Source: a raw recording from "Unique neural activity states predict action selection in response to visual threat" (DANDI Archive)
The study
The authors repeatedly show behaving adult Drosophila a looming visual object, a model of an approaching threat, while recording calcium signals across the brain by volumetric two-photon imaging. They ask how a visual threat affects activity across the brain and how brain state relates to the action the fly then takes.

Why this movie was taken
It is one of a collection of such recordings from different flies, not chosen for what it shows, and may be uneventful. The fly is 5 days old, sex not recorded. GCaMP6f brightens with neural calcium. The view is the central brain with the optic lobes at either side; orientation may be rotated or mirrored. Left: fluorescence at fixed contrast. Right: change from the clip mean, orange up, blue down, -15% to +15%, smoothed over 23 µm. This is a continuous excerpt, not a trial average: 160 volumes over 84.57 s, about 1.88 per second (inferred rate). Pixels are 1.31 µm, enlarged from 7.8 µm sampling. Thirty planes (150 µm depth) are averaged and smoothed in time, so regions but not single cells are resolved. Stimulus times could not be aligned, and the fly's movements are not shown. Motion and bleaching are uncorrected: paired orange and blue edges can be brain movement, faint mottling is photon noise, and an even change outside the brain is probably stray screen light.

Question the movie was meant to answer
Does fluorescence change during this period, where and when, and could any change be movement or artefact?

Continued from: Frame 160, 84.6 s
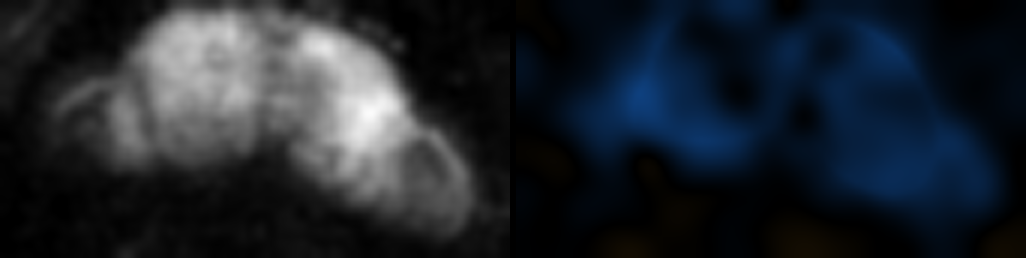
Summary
Neurons of the fly's central brain and optic lobes report their pooled calcium through GCaMP6f. In other work, LC4 and LPLC2 neurons carry looming signals from the optic lobe to the giant fibre [PMC12350164], through glomeruli lying mostly in the lateral central brain [PMC5293491], while walking, but not grooming, raises calcium across the brain [PMC6395010, PMC10168698]. Here the central brain never held one state. Both halves rose together by about 2 to 3% near 2.1–2.7, 11.2, 28.2, 34.6 and 42.6 s, and fell together near 17, 40.4, 55.8, 69.7, 77.1 and 84.6 s, with the deepest dips about 3 to 4% below the mean.

Three processes are mixed. The brain rocked within about 2 µm of its mean position, which explains most of the change along the convex margin, as at 24.5, 53.2 and 70.7 s. Interior and optic lobe changes were much larger than that movement predicts. A small spot in the midline's convex notch brightened seven times by 20 to 30%, at 11.2, 23.4, 32.4, 43.6, 51.6, 68.1 and 82.4 s, for about two seconds each.

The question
Yes, fluorescence changes throughout. Opposed gain and loss at the convex and concave edges is largely movement: in-plane displacement accounts for about 60 to 70% of the variance at the convex margins, but almost none in the interior of either half. The shared rises and dips therefore probably include changes in pooled activity, though a depth shift cannot be excluded in this plane-averaged view. Fluctuations of similar size occur in another fly's continuous recording. A slow decline of about 2% per minute, probably bleaching or drift, makes late values look lower but cannot produce drops within two seconds.

No looming response can be identified. In trial averages from other flies in this study, looming produced brief local rises, about a second long, around the optic lobe and lateral central brain, with little brain-wide change. Here the optic lobes swing by 5 to 13%, and rise about half a second to a second before the central halves near 10 and 41 s, but no rhythm near 7.5 s, the presentation interval in those flies, stands out from chance. Weak or irregular responses would be missed, so looming is not excluded.

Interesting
First, the notch events recur every 8 to 17 s at almost the same place, with the brain on either side of its mean position. They could be bouts of firing in a few midline cells, or a local movement in depth, perhaps tied to a repeated action. Confidence is moderate that sideways sliding is not the cause, low for a neural source. Unaveraged planes and proboscis and leg video would test it.

Second, four broad dips come after 54 s. They could reflect falling arousal, but once the slow decline is allowed for, the dip near 17 s is about as deep, so their lateness is weak evidence. Confidence in a neural cause is low to moderate. Co-expressing a calcium-insensitive red fluorophore, with walking recorded, would separate activity from depth shift and bleaching.

Third, the optic lobe's early rise at 10 and 41 s could be visual drive reaching the central brain, or one arousal signal arriving at different times. Confidence is low, because the lead is close to the sampling interval. Faster imaging aligned to the photodiode would decide.

